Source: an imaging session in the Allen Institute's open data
# Surges, lulls and rebounds in the visual cortex of a mouse that stopped working

A stimulus is supposed to steady the cortex. In many studies, the fluctuations that neurons share shrink when there is something to look at. In this mouse, an hour of flashed photographs went with the opposite. As the hour wore on and the animal sat still, hundreds of neurons in primary visual cortex surged and fell quiet together, in ways that the picture on the screen did not predict. In still moments the deeper cells averaged about six times the correlation they had on a blank screen, although the mouse may also have been drowsier.

Beneath those swings the circuit stayed orderly. Neurons at one middle depth answered first, and many of them marked the moment a picture vanished. Deeper neurons paused and then became active late in the blank that followed, many of them after particular pictures. The population also kept signalling changes of picture after the mouse had given up reporting them.

## The circuit and the experiment

Signals from the eye reach primary visual cortex through the thalamus, mainly in layer 4. From there they spread up to layers 2 and 3 and down to layer 5. Layer 1, at the surface, holds a few inhibitory neurons among fibres from distant parts of the brain.

This 16-week-old female made a fast calcium indicator, jGCaMP8s, concentrated in the cell bodies of excitatory and inhibitory neurons alike. The Allen Institute recorded a column 400 µm wide at eight depths from 42 to 328 µm, about 9.5 times a second. It yielded 2,653 neurons once likely duplicates were set aside. Most are presumably excitatory, but no cell's type is known. Activity is given as percentage change from baseline fluorescence (ΔF/F).

The mouse was at a late stage of training in change detection. One of eight photographs appeared for 0.25 s, followed by 0.5 s of grey, over and over. When the photograph changed, a lick within 0.75 s earned water. The hour held 4,796 flashes and 309 changes, five of them unscored warm-ups. Five minutes of grey screen came before and after it, and a film ended the session. The mouse rarely ran during the task, and it largely stopped licking after about 33 minutes.

The standard results held. About 64% of neurons responded to the first showing of at least one image, typically two of the eight, and 75% responded repeatably to the film. The population identified the image on 99.9% of flashes in held-out trials.

## 1. The deeper cells fall into step when a still mouse watches flashes

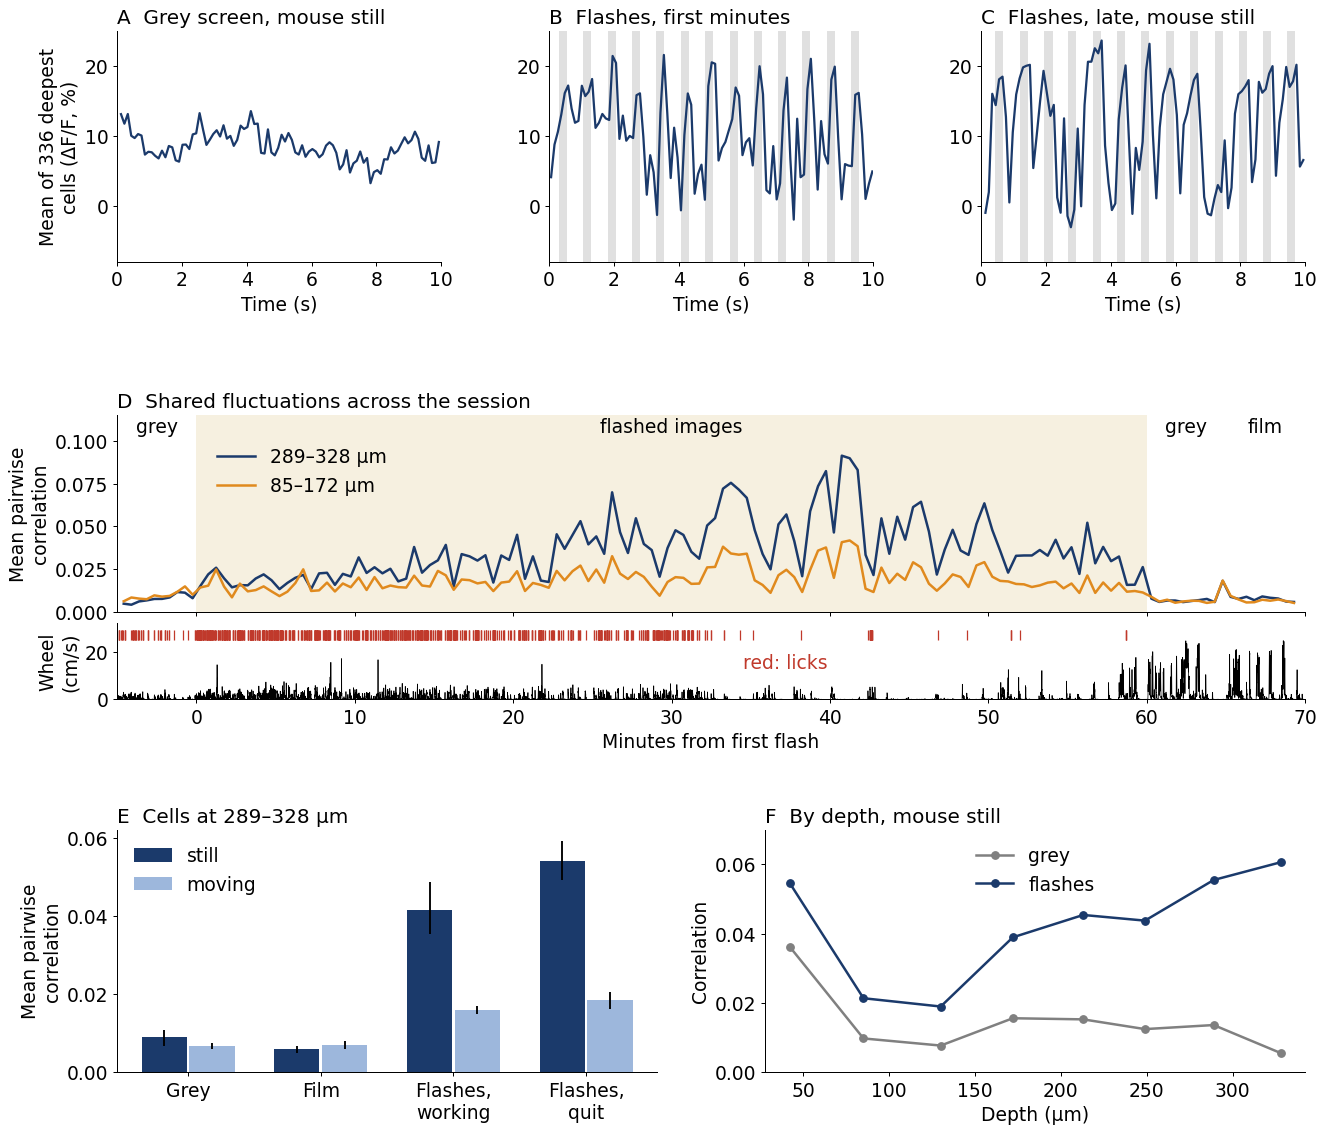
On a grey screen, the average activity of the deepest neurons wandered gently (A). Early in the task it followed the flashes, shown as grey bars (B). Later it also swung on its own schedule, sometimes collapsing in the middle of a flash or bursting between two (C).

The correlation between pairs of cells, beyond their average response to each image, measures this shared activity. With the mouse still, neurons at 289–328 µm had a mean correlation of 0.009 on grey, 0.006 during the film and 0.052 during the flashes (95% interval 0.048–0.057). Movement on the wheel cut the value during flashes to 0.017, but made little difference on grey (E). The rise from grey to flashes was about tenfold at 328 µm, where cells were least correlated on grey, and two- to fourfold at 85–289 µm. Layer 1 was fairly correlated in both conditions (F).

The synchrony built slowly (D). It averaged 0.019 in the first ten minutes and 0.054 between minutes 33 and 50, then eased to 0.032 in the last ten, when the mouse grew restless. Quitting was not its trigger, because still moments in the working period already reached 0.042. Grey came only before and after the task, so the sixfold contrast partly reflects timing. Against the neighbouring grey, it was under twofold in the first ten minutes and about 3.5-fold in the last five.

Some 99% of the deep neurons rose and fell with the group. Responsive cells more than 300 µm apart kept about 70% of the correlation of close neighbours. Similarly tuned pairs were more tightly linked than oppositely tuned pairs, at about 0.07 against 0.04. Brain movement is an unlikely source, since the swings were largest in a motionless animal. They also survived subtracting all the fluorescence of the surrounding tissue, which argues against background glow.

Other work offers a candidate mechanism. Visual stimuli can set off 3–5 Hz oscillations in mouse visual cortex that reduce its responsiveness (Einstein et al., 2017, Journal of Neuroscience). Such rhythms involve the thalamus (Nestvogel and McCormick, 2022, Neuron), and familiar stimuli promote similar ones (Gao et al., 2021, Journal of Neuroscience). Here an extra population burst came about 0.35 s after the image vanished, on 17% of flashes when the mouse was still and 2% when it moved. No sustained rhythm appeared, although the imaging was too slow to resolve one near 5 Hz. My guess is that each flash jolts a drowsy loop between thalamus and cortex into a pause and a rebound. The pupil was not available, so the mouse may also simply have been more alert during the grey periods and the film.

## 2. Lulls weaken the image but do not erase it

A lull just before a flash cost the circuit little. Late in the session, a flash that arrived during the quietest fifth of moments brought the deep cells to an average of 8% ΔF/F. A flash in the busiest fifth brought them to 16%. Yet the pattern across the column that distinguishes one image from the others was only about 16% weaker, and it identified the image every time in both conditions. That included new images, where no trace of an earlier showing could help.

A lull during the flash itself cost more. On the fifth of flashes when one set of deep cells was quietest, the pattern in all the other cells was about 40% weaker than on the busiest fifth. Strongly driven deep cells fell from 45% to 20% ΔF/F, and barely driven ones from 8% to zero. The whole population still identified the image every time, but random groups of 50 cells slipped from 81% to 70% correct.

The image probably survives because a lull turns responses down together, leaving the same cells on top. These eight photographs are easy to tell apart, and finer distinctions might suffer more. While the mouse was working, the size of the swings in the three seconds before a change did not predict whether it would lick.

## 3. The timing of responses differs with depth

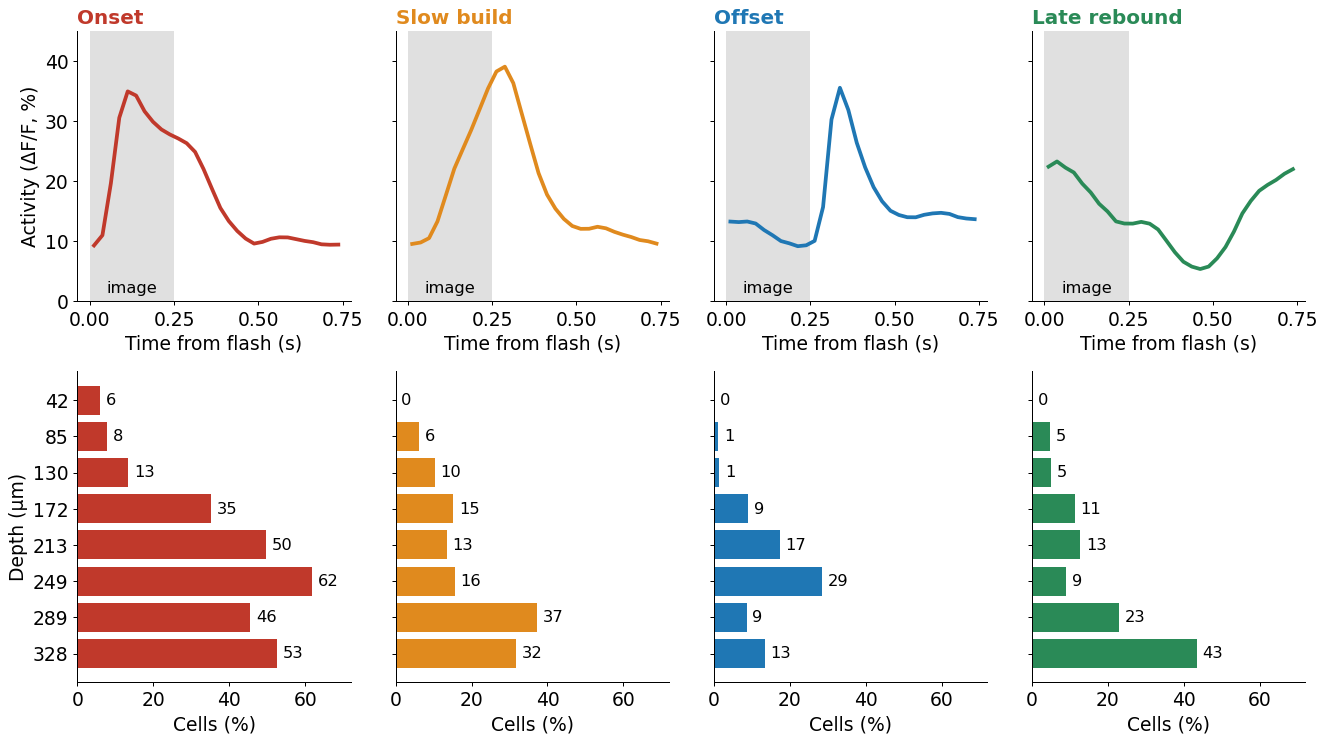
Responses to a repeated image took four forms. Some leapt at its onset, some built slowly while it stayed on, some came sharply at its offset, and some rose late in the grey gap. The bars count cells with a repeatable rise of at least 10 percentage points for at least one image. One cell can show several forms, and onset responses were the commonest at every depth.

Neurons at 249 µm led. Averaged over many flashes, their onset responses reached half height a median of 62 ms after the image appeared. Cells above followed in order, at 68 ms for 213 µm, 73 ms for 172 µm and 82 ms for 130 µm. Cells below lagged too, at 77 and 81 ms. The 130 and 249 µm planes were scanned at the same instant, so their 20 ms difference does not come from the microscope.

The leading depth also marked endings most often. Offset responses occurred in 29% of cells at 249 µm, against 1% at 130 µm and 9% at 289 µm. They peaked about 90 ms after the picture disappeared. Slow responses instead were commonest at 289 µm, in 37% of cells, and late rebounds at 328 µm, in 43%.

Offset neurons were mostly not a separate class. Of the 324, 69% gave an onset response to some other image, yet only 4% of offset responses came with an onset response to the same image. This is what a classical simple cell should do, although receptive fields were not mapped. If a picture puts dark where the cell prefers light, the return to grey is a step in its preferred direction.

Early responses with this opposition between onset and offset suggest strong thalamic input near 249 µm, as in layer 4. Cell bodies at 328 µm were about a quarter larger in area than those just above, which hints at the top of layer 5. Both depths are shallow for those layers, so the assignment is a guess.

## 4. Onsets adapt after one flash, while offsets hardly adapt

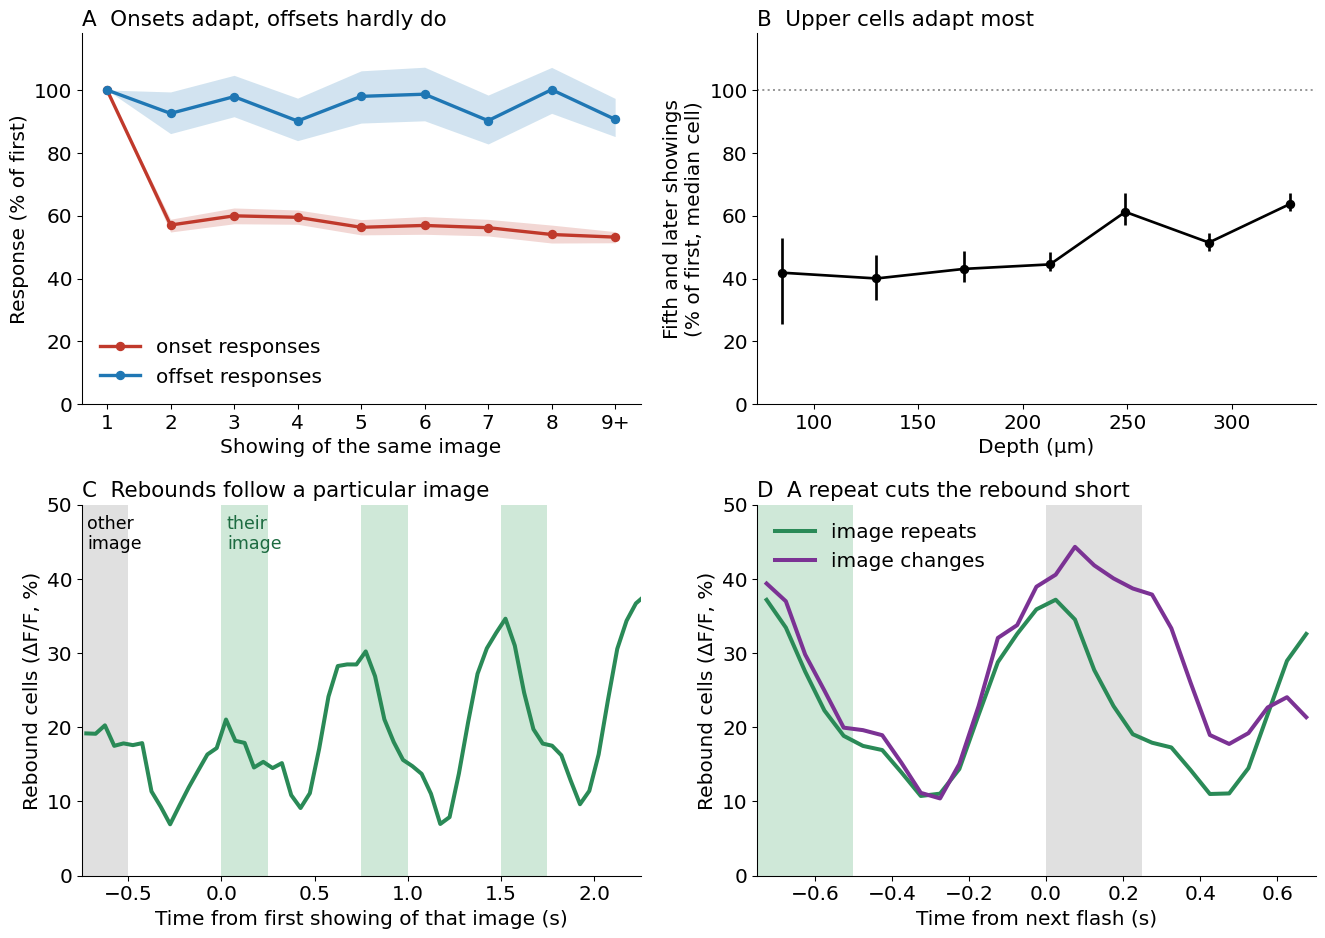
One showing was enough to produce nearly all the adaptation. Onset responses fell to 57% of their first size on the second flash and averaged 55% from the fifth onward (A). Offset responses stayed at 96% (95% interval 90–101%). The contrast held among cells at the same depths. The circuit thus treats the arrival of a picture as news only once, but reports its departure almost equally every time.

Adaptation was stronger in the upper cells (B). The median responsive cell at 85–213 µm kept 40–45% of its first response, whereas cells kept 61% at 249 µm, about half at 289 µm and 64% at 328 µm. The first showing of an image therefore stands out most in the upper layers.

Depressing synapses have been proposed as the memory that solves this task (Hu et al., 2021, PLoS Computational Biology). The step between 249 and 213 µm would fit extra depression as signals pass upward. The offsets complicate the simplest version, because they recur just as often and barely weaken. Perhaps the suppression during each flash lets their pathway recover.

Across the hour, responses to changes and repeats both fell by about a quarter. Overall fluorescence also faded by 5–11%, so some of this decline may be optical.

## 5. Deep neurons pause, and some rebound after particular images

The grey gap was not empty. About 0.2 s after the image vanished, average activity at 328 µm dipped to half its level on a long grey screen. In 419 neurons across the column, 16% of the total, activity then climbed by more than 10 points before the next flash. For some, this was largely recovery from the shared pause. But about 250, including a quarter of the cells at 328 µm, ended the gap more than 10 points higher after particular images than after the rest. The rise was present in uncorrected fluorescence, and occurred whether the mouse was moving or still.

The most selective of these neurons reached 34% ΔF/F at the end of the gap after their own image, on held-out trials. They reached 15% after other images and idled at 11–13% on a long grey screen. The rebound thus overshot their resting level. It was already 28% after the first showing and was fully grown by the third (C, above).

The next flash decided what happened to this activity (D). A repeat of the same image brought the cells down to 19%. A different image left them at 39%. For a moment after a change, the deep population therefore carries the old picture as well as the new one.

This resembles a prediction that is cancelled when it comes true, but a plainer account fits. Even on its first showing, when it could not have been expected, their image drove these cells about 5 points less than other new images did. They may rebound from image-specific inhibition, forming something like a negative afterimage, although on average the image did not push them below rest. In this task, ramps between flashes are known in one inhibitory class, the VIP cells, and were rare in excitatory cells of layers 2 and 3 (Garrett et al., 2020, eLife). The rebounding cells at 328 µm seem too numerous to be VIP cells alone.

## 6. The cortex registered changes that the mouse left unanswered

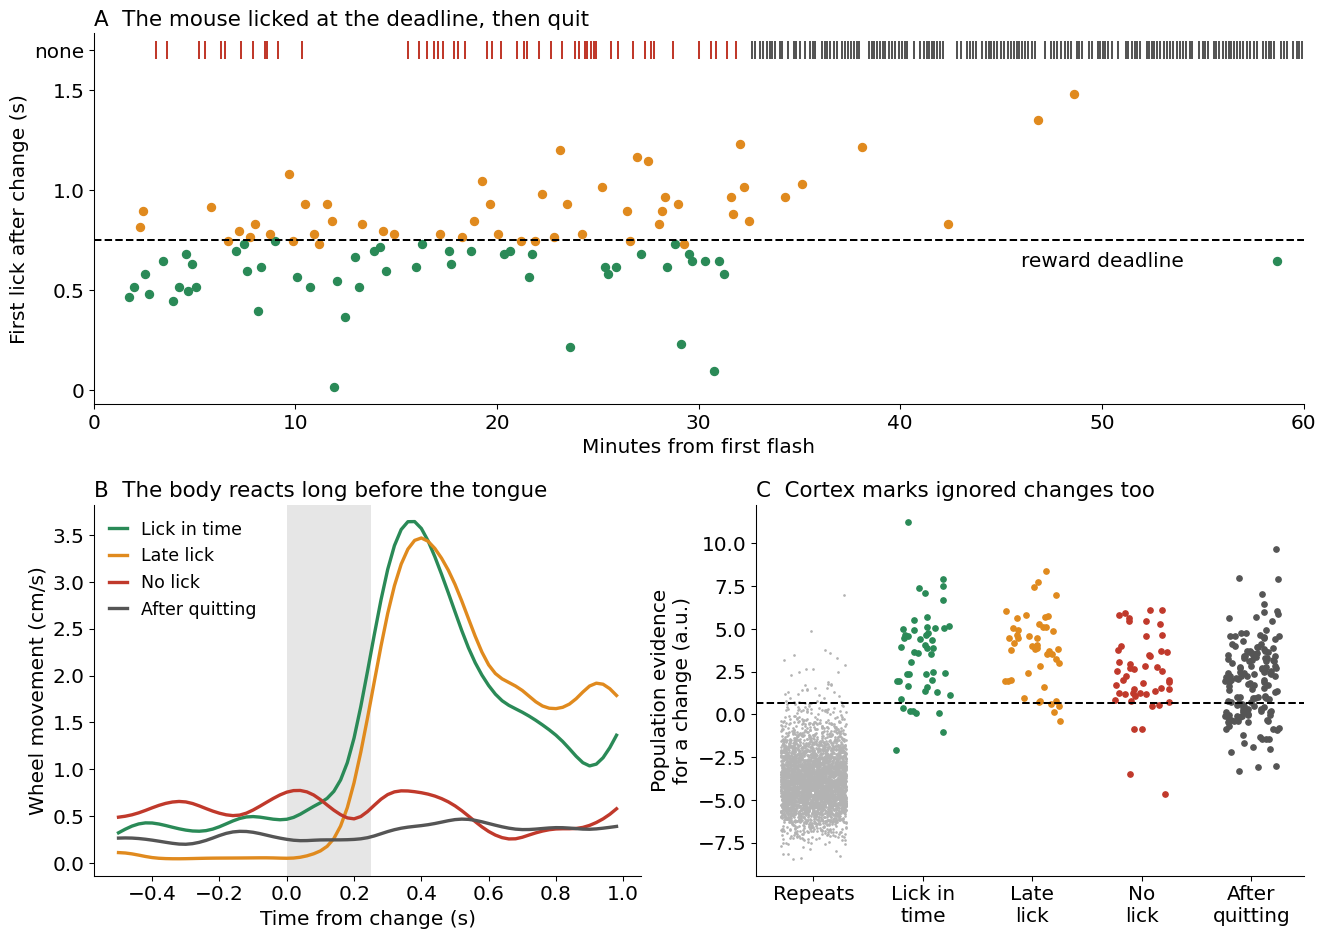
By its score, the mouse did poorly even while working, earning water on 50 of 145 changes. On another 46, however, it licked just too late (A). Its median lick came at 0.73 s, almost exactly on the deadline. Altogether it licked within 1.5 s of 66% of changes, against 21% of comparable repeats and 38% of the task's 21 sham changes. After minute 33 it answered only 7 of 159.

Its body reacted much sooner than its tongue (B). Starting from rest, it twitched the wheel on 79 of 87 changes that drew a lick, and on only 3 of 41 that did not. The twitch began a median of 0.22 s after the change when the lick was timely, and 0.25 s when it was late. Many of the scored misses were evidently detections with a slow finish.

The neurons distinguished most changes whatever the outcome (C). A weighted sum of their activity, with a threshold that only 1% of repeats crossed, flagged 86% of rewarded changes, 91% of those answered late and 88% of those left unanswered. After the mouse quit, it still flagged 69%. The animal answered only 2 of 16 changes to one photograph, although the population flagged most of them.

Cortex and choice were not wholly independent. A change raised average activity 6.5 points above a repeat when the mouse licked, and 4.1 points when it did not (p = 0.003, comparing within images). In the earliest part of the response, before the wheel moved, the difference was uncertain (p = 0.08). Some of it may therefore reflect the movement itself.

Most failures probably arose in how later circuits used the signal, or in motivation. The photograph that the mouse answered least produced the smallest average excess. The animal may have relied on the overall size of the surge, although eight images are too few to establish that.

## 7. Some layer 1 cells fall quiet during flashes, and a few have slow episodes

The 33 neurons at 42 µm largely ignored repeats. Only 3 responded clearly to a repeated image, while 15 responded to a first showing.

When the flashes finally stopped, their average activity rose by 13 points within a few seconds, against 3 points in the cells below, before the mouse began to run. Eight cells carried most of it. The start of the film raised the layer by 26 points, against 9 below, and recruited five of the same eight. The start of the flashes did the opposite to those eight. They averaged 15% ΔF/F on the opening grey screen and 2% over the first five minutes of the task. Each transition happened only once, and the layer rose by 13 points or more on eight occasions in mid-task, always with movement on the wheel.

Layer 1 interneurons are known to receive long-range input and to inhibit the dendrites of deeper cells (Abs et al., 2018, Neuron). My guess is that this small group follows arousal and is held down by the repeated flashes.

Three layer 1 cells also had episodes lasting minutes. One surged 22 times, a median of 150 s apart, and trailed off over about a minute each time. Another stayed at more than twice its resting fluorescence for 44 minutes and returned to baseline after the flashes ended. The surrounding tissue did neither. Some cortical interneurons can fire persistently after prolonged excitation (Suzuki et al., 2014, Frontiers in Cellular Neuroscience), and these could be examples. Two of the three looked filled with indicator, however, so poor cell health is a serious alternative.

## What this session adds

In this one column of one mouse, the same half second of grey held several different things: a fast report that a picture had gone, a pause followed in some cells by a rebound specific to that picture, and collective swings that depended on the animal's state. Each had its own distribution in depth, and an average over all cells would blur them together. The mechanisms remain inferences from calcium signals. Varying the length of the gap would show whether the rebounds are timed from the last picture or toward the next. Recording the thalamus and pupil would test whether the surges and lulls belong to a drowsy visual system being driven by flashes.

